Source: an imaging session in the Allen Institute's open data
# Silenced by licking, roused after drinking: the habits of a motor cortex circuit whose firing earns water

A thirsty mouse could earn water by making one neuron in its motor cortex fire. The neuron did fire, often and strongly, but many of its big bursts were useless. One came regularly about six seconds after the water, when nothing could be earned.

That burst was one stage of a sequence that ran through the local circuit after most drinks. Licking shut down most of the recorded cells. One cell fired as the tongue left the spout, two more restarted about a second later, and then five cells, the chosen neuron among them, erupted together. Meanwhile three cells that were almost silent at rest switched on during the last three millimetres of the water spout's approach. The mouse showed no clear learning in this session, so the recording mainly reveals the patterns that learning would have had to work with, or overcome.

## The circuit and the task

Layer 2/3 of primary motor cortex is a recurrent network of excitatory and inhibitory neurons. It receives sensory input and passes its activity to the deeper layers that influence movement. Here, 22 excitatory neurons were followed 125 µm below the surface, near the top of this layer, in a head-fixed male mouse about a year old. They expressed GCaMP6s, a slow calcium indicator that brightens when a cell fires. Activity is given as the percentage by which a cell's fluorescence, including some glow from surrounding tissue, exceeded its own quiet floor. The experimenter picked the cells, so their proportions are not a census of the cortex.

One cell, the conditioned cell, drove a motorised spout. The brighter it became above a threshold, the faster the spout stepped towards the mouth, 0.685 mm at a time. Nine steps within ten seconds made water available at the next lick. After a failure the spout stayed where it had stopped for several seconds. The spout withdrew, and a sound began a new trial, only once the conditioned cell had been quiet for half a second.

The cells were watched for four minutes at rest and then for 81 trials over 24 minutes, of which 42 were rewarded. The task also scheduled a period of blue-light stimulation, typically 2.6 s long, after every trial. The records do not say what it illuminated, or what two earlier brain injections contained, so it is treated below as a rival explanation.

Mice usually learn this task within minutes. Across many sessions, the conditioned cell's response roughly doubled in 40 trials while most neighbours changed little (Daie and colleagues, 2026 preprint, PMC12991118). Unless credited to other work, the numbers below come from this one session.

## Licking silences most of the cells, with or without water

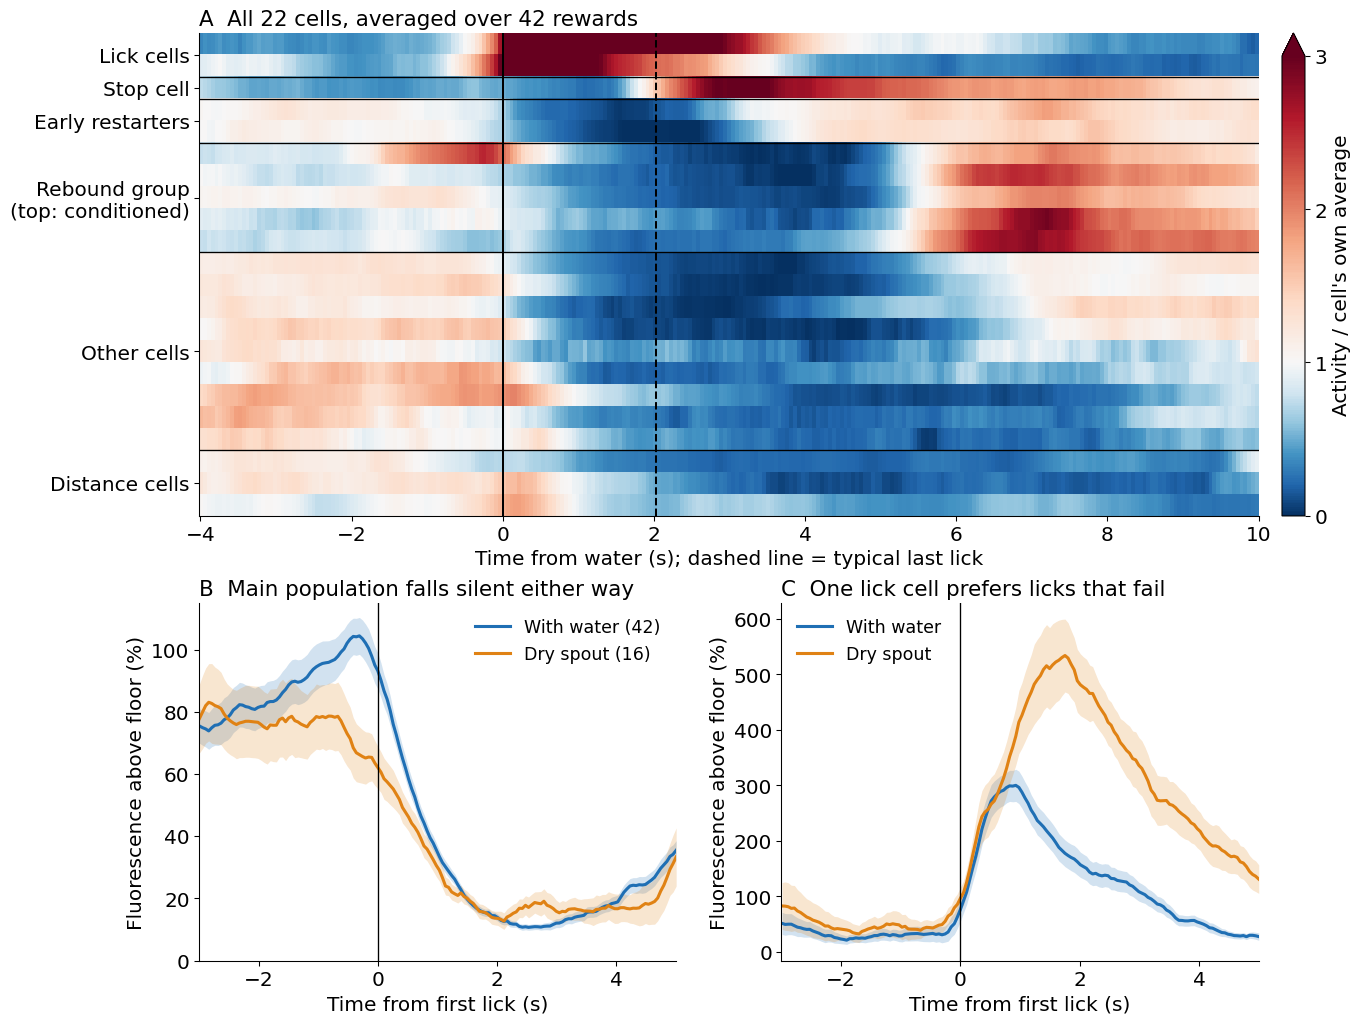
Between 1.5 and 3 s after water arrived, 18 of the 22 cells were reliably less active than at randomly chosen times (panel A). Most retained less than a third of their usual signal, and the conditioned cell retained 17%. Twelve cells that tended to fluctuate together, called the main population here, dropped from an average of 75% above floor to 12%. They fell below half their usual level after every one of the 42 rewards. Two of the other six were distance cells, described below, whose preferred spout positions had simply been passed.

Water was not needed. The tongue could already reach the spout at step eight, one step too early, and the mouse made 16 distinct bouts of dry licking. These brought the main population down to 16%, although a typical dry bout had only 7 licks against 18 for a drink (panel B). The decline began around the first tongue contact, with no reliable drop in advance.

The blue light does not account for this. The silence was complete before the light period began, and light periods without licking left activity intact (62% before, 71% during).

Brain movement is a harder rival. Licking shifted the tissue by about 1 µm sideways and 2 µm in depth, and it settled only three to four seconds after the last lick, about when the silence ended. Similar depth shifts away from licking barely changed the signal. Sideways shifts without recorded licks did coincide with a halving of activity, which could mean either licks that missed the spout or some artefact. Yet two cells brightened strongly as the others dimmed, and the dimmed cells recovered seconds apart. A small common displacement explains neither fact well.

The likely cause is a change of network state that accompanies mouth movements, through local inhibition or withdrawal of excitatory input. There is a precedent in whisker motor cortex, where about half of layer 2/3 neurons reduce their firing as whisking starts and very few increase it (Sreenivasan and colleagues, 2016, PMC5196025). No inhibitory cells were recorded here, so the mechanism remains an inference.

## Two lick cells distinguish a drink from a failed attempt

The two cells that brightened during licking had opposite preferences. One responded about twice as strongly when water came, reaching 291% against 153% in roughly the first second. That might simply reflect more vigorous licking.

The other cannot be explained by the number of tongue contacts (panel C above). It began both kinds of bout alike, as expected, since 32 of the 42 drinks also began with dry licks. When water came, its signal peaked about 0.4 s later and declined while the mouse was still drinking. When none came, it kept climbing. From 1.5 to 3 s after the first lick it stood at 448% after dry bouts and 150% after rewarded ones, three times the response for fewer than half the contacts. With the spout at step eight but no recent licking, it was only weakly active.

This cell may signal that an expected reward is missing. It could equally follow the effort of stretching the tongue towards a barely reachable spout, since dry licks nearly always happened one step farther away than rewarded ones. In either case, this patch of cortex distinguishes the two outcomes within about a second.

## Activity returns in three stages

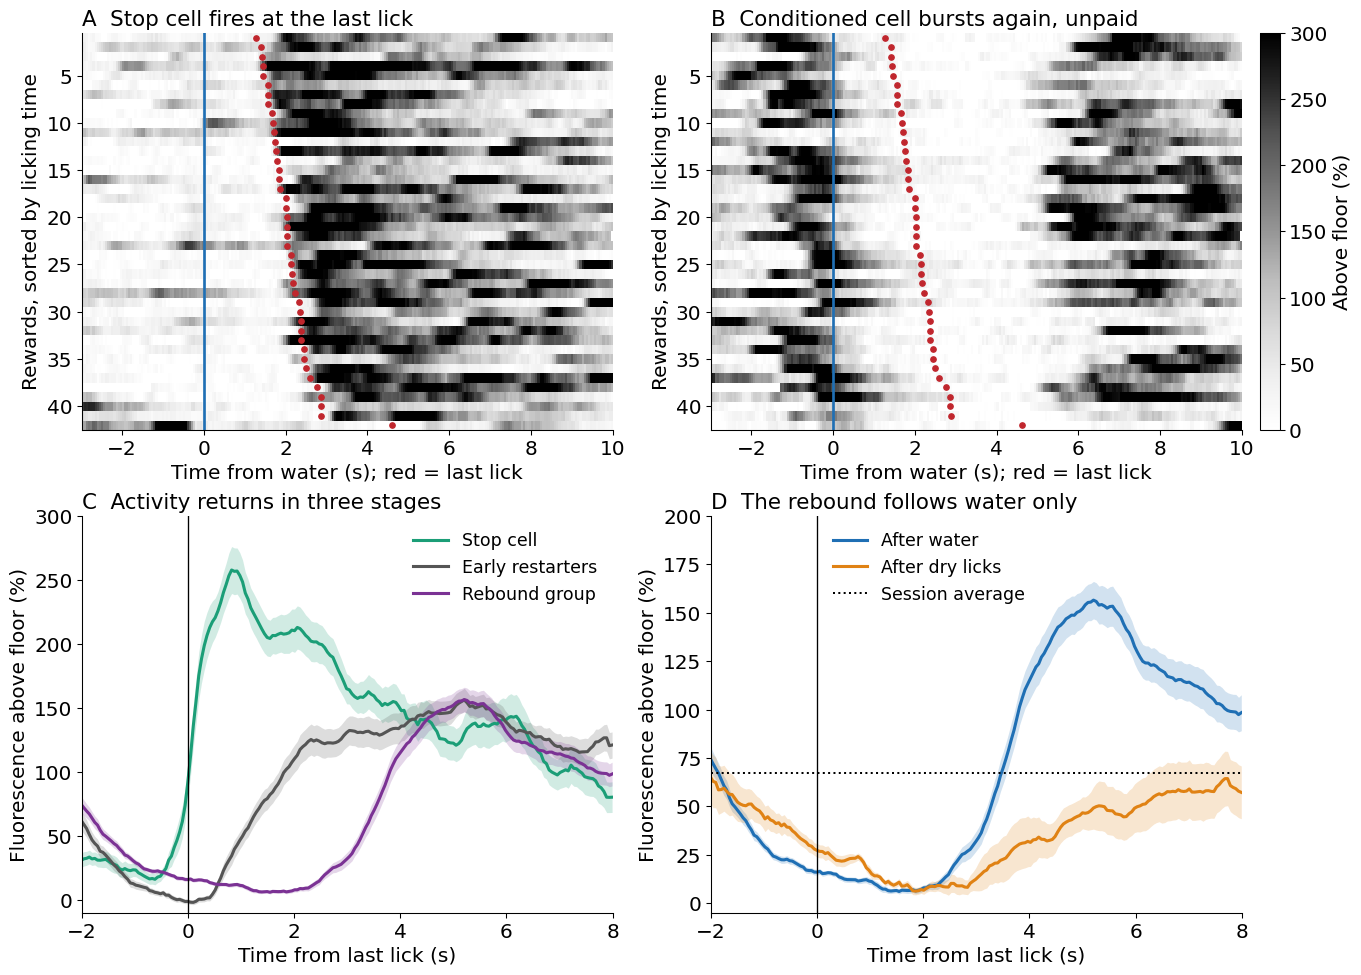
Drinking lasted about two seconds and varied from trial to trial. One cell tracked its end closely (panel A). This stop cell was quiet during the drink and switched on a median of 0.06 s after the last tongue contact. On half the trials its onset fell between 0.10 s before and 0.25 s after that contact. Each extra second of licking delayed it by about 0.9 s, so it followed the end of the action and not a fixed interval from the water. Around the end of dry bouts it rose more weakly and gradually.

Two early restarters came next, 1.1 and 1.5 s after the last lick. A group of five cells waited until 3.5 s, with the middle half of onsets between 3.1 and 3.8 s (panel C). Three more cells of the main population returned at about the same time. The order of stop cell, early restarter and conditioned cell held on 29 of the 34 trials in which all three could be timed.

The stages may follow successive phases of behaviour, such as retracting the tongue, swallowing and settling, each with its own input to cortex. The lingering displacement of the brain hints that the mouth kept moving after its last contact. Alternatively, one slowly fading suppression could release some cells before others. Signals tied to the end of a lick bout are known in the cerebellum (Gaffield and colleagues, 2022, PMC9075950), which is one possible source for the stop cell. Nothing here shows that one stage triggers the next.

## After water, the conditioned cell's group overshoots

The five late cells did more than recover. Six to eight seconds after water they reached 1.8 to 2.6 times their session averages. The conditioned cell burst again within ten seconds of 34 of the 42 rewards (panel B above), and 31 of those bursts began before the next trial did. Its typical peak in this period, 324%, nearly matched the 342% of the burst that had earned the water. This cell burst often anyway, so what stands out is the timing. A burst began five to seven seconds after two thirds of rewards, against 22% of arbitrary two-second stretches.

Being silenced was not enough to cause this rebound. Dry licking suppressed the group about as deeply, but four to six seconds after the last lick it stood at only 42%, compared with 144% after a drink (panel D). Five dry bouts with no further licking to interfere gave the same result. This argues against a simple cellular rebound from inhibition, although dry bouts were shorter and left the mouse still waiting for water.

The light period usually ended near the time of the rebound, but its length varied and the rebound did not follow it. The group's onset correlated weakly with the end of licking (0.38) and not with the end of the light (−0.11). It preceded the end of the light on 15 trials, and no comparable overshoot followed the light after failures.

The group existed before the task. At rest its five cells had an average pairwise correlation of 0.32, against 0.10 for all pairs. Across the other 21 cells, the more closely a cell had followed the conditioned cell at rest, the larger its later rebound (rank correlation 0.75). The rebound was also present from the first third of the session and did not grow. Shared input or recurrent connections probably bind these cells, and something that follows drinking, perhaps a postural adjustment or a shift in arousal, recruits them together.

Daie and colleagues describe activity that lingers after reward in conditioned cells. Here the late activity was a new burst, separated from the first by several seconds of silence. The two bursts also differed in company. The one that earned water was largely solitary: the conditioned cell rose by 126 percentage points in the last second, and no other cell by more than 29. The task selects for this cell's bursts, so that contrast does not prove deliberate control. It does show that the cell can fire strongly without its group.

## Three cells report that the spout is near

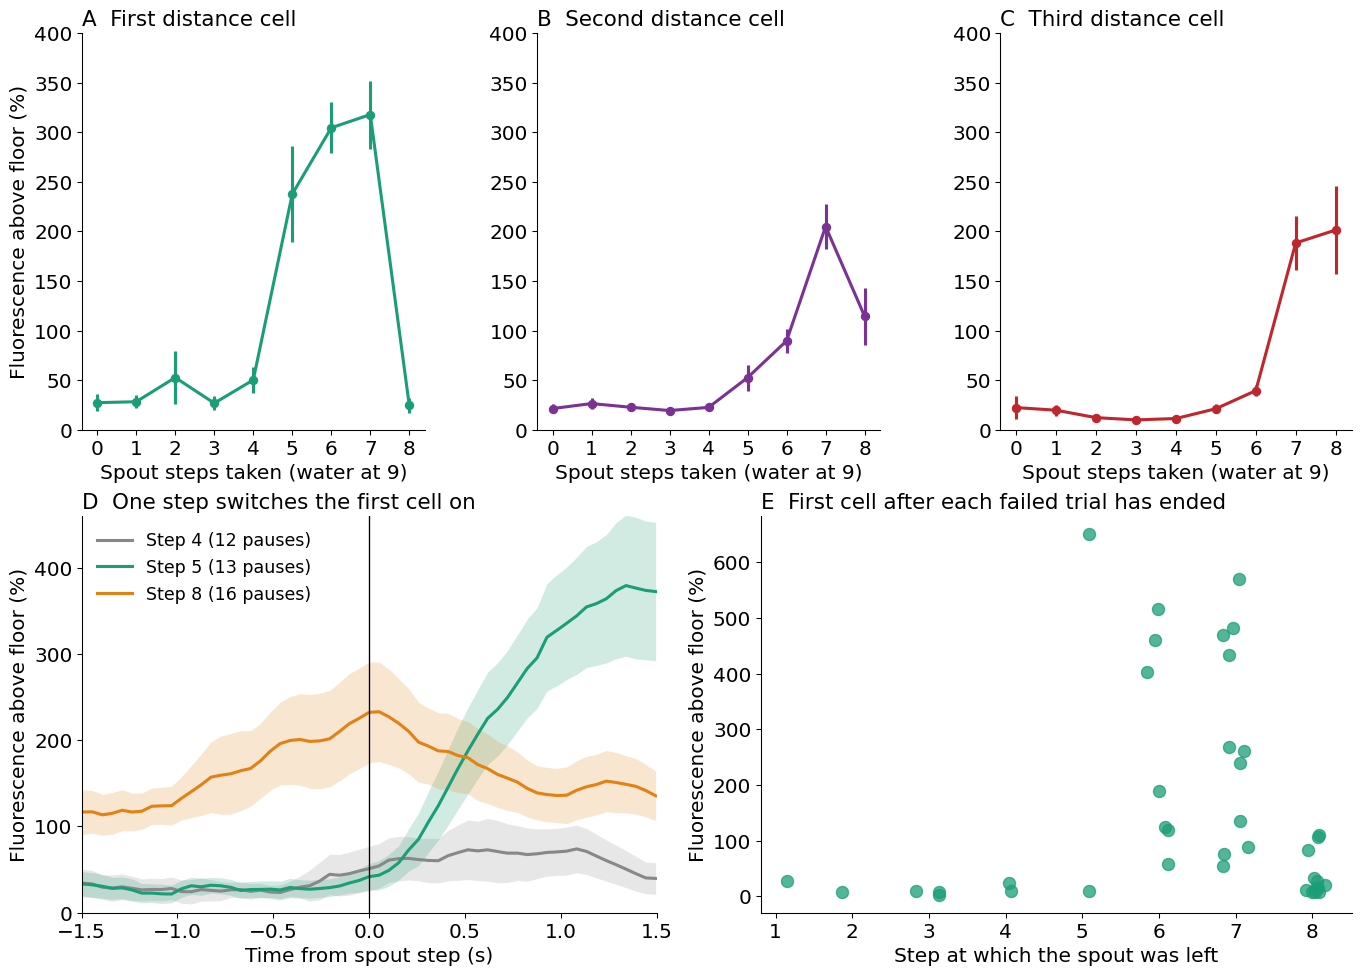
Three cells were active for no more than 1.5% of the rest period but for 17 to 23% of the task. Each responded over a narrow range of spout positions (panels A to C). The first was active at steps five to seven, a band about 2 mm wide. The second built up to a peak at step seven. The third switched on at step seven and remained on at step eight.

The first cell's band began sharply. When the spout paused at step four, the cell usually barely responded. When it paused at step five, just 0.685 mm closer, the cell rose on average from 28% to about 380%, getting halfway there in 0.6 s (panel D). Its fall at step eight is harder to interpret, because that is where licking began. From moment to moment the signal was coarser than these averages suggest. Together the three cells told near positions (steps five to eight) from far ones 83% of the time, but identified the exact step only 36% of the time.

These cells were not counting time. Away from licking, spout position predicted 36 to 47% of their variance on held-out trials. Time since the trial began predicted 5 to 8%, and brain movement at most 13%. Position predicted no more than about 15% in any other cell.

Their activity also outlasted the spout's movement and even the trial. In the seconds after a failure, with the spout parked and no water obtainable, the first cell exceeded 100% on 15 of 20 trials that had ended at steps five to seven. It did so on none of the seven that ended farther away and on two of the twelve that ended at step eight (panel E). During long pauses all three cells were still strongly active five to seven seconds after the spout arrived.

Touch is a plausible source. In the published version of this task, a pole on the spout lets the whiskers sense its approach, and neurons in whisker sensory cortex can be tuned to particular distances from a wall (Sofroniew and colleagues, 2015, PMC4764557). The three cells could also reflect position-specific movements, such as whisking against the spout or licking the air, which were not measured. Either way, information about progress towards water is present in the same small population as the cell that produces that progress.

## The conditioned cell showed no clear learning

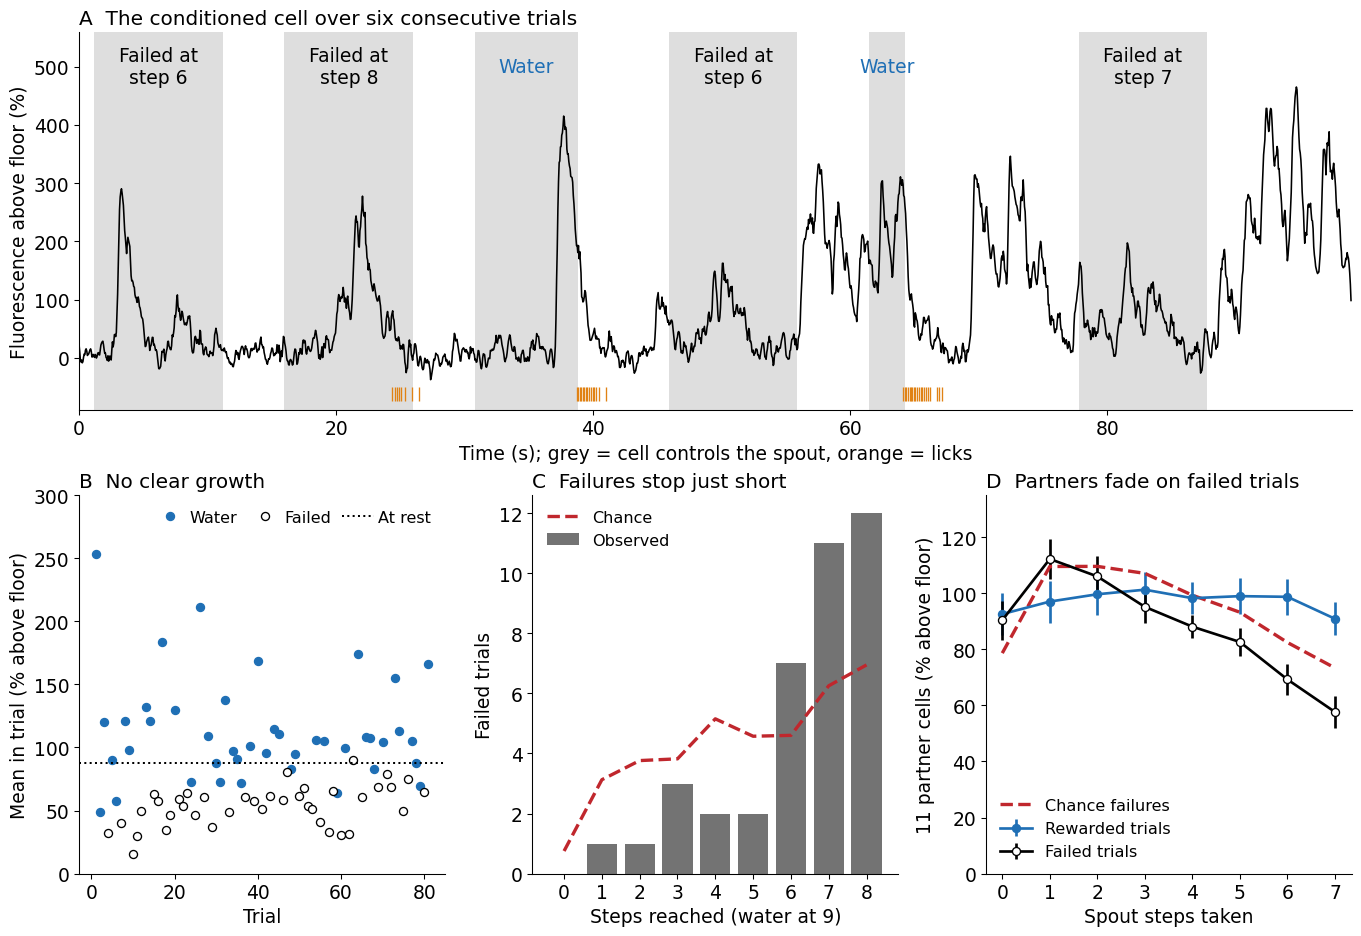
The mouse earned 13, 15 and 14 rewards in successive blocks of 27 trials. The conditioned cell's average activity per trial was 85%, 83% and 86% in those blocks, compared with 87% at rest (panel B). Counting every second of trial time equally gives a modest rise, from 65% to 79%, but only because the cell's floor sank. The raw brightness that drove the spout did not change.

Nor was its firing usefully timed. A model of the spout, fed the cell's real activity, reproduced 83% of trial outcomes and succeeded on 47% of trials. Started at arbitrary quiet moments in the session, it succeeded on 49%. Fed the cell's resting activity, it succeeded on 37 to 60%, depending on whether a quiet start was required. The cell's ordinary bursts were therefore enough to explain the observed 52% success rate.

About two thirds of the cell's above-threshold signal fell between trials, when it could not move the spout (panel A shows examples). Those gaps filled 54% of the session, partly because the rules make the next trial wait for silence. The mouse won 39% of trials after a reward and 64% after a failure, and two to four seconds into those trials the cell stood at 67% and 121% respectively. With 80 pairs of trials, that evidence is modest. The rebound did not appear to use up the cell's next burst: the mouse won 12 of 20 trials after its larger rebounds and only 4 of 21 after its smaller ones.

None of this shows that the mouse could not learn. The spout's sensitivity was roughly halved within the first four trials, and the threshold changed several times. The mouse had also done 24 earlier trials that day for which there are no traces.

## Failures stall just short of the water

Failures were mostly near misses: 30 of the 39 ended at steps six to eight, against about half of the failures in arbitrarily timed model trials (panel C above). During trials, the conditioned cell started new bursts about 18 times per minute of quiet while the spout was at step six or farther away. At steps seven and eight the rate was 4 per minute.

One guess is a self-defeating loop. The cell brings the spout close, the mouse licks too early or prepares to, and the state that silences the main population sets in before the last steps are made.

The evidence for such a brake is thin. The low burst rate rests on three bursts in 45 s, and the difference vanished when the spout was parked between trials (16 against 14 per minute). The conditioned cell's eleven partners in the main population did fade on failed trials, from 112% at step one to 58% at step seven (panel D). But a trial fails when the conditioned cell falls quiet, and its partners tend to fall quiet with it. Model failures, timed without regard to the real spout, showed most of the same decline, from 110% to 73%. On rewarded trials the partners held steady at 90 to 100% through step seven.

## What this circuit suggests

In this mouse, the conditioned cell belonged to a group that was active at rest, silent during licking and most active a few seconds after a drink. Other cells nearby marked the approach of the spout, the outcome of a lick and the end of a bout. The session cannot say how these cells are connected, or whether they sense the movements of the face or help to command them.

It does suggest a testable guess about why some neurons are harder to condition than others. A cell that is silenced by eager licking, and excited well after the reward, may have its natural timing set against the task. A cell excited by the nearing spout would have the opposite advantage, because each late step would encourage the next. Conditioning one of the distance cells in this same field would test the idea.

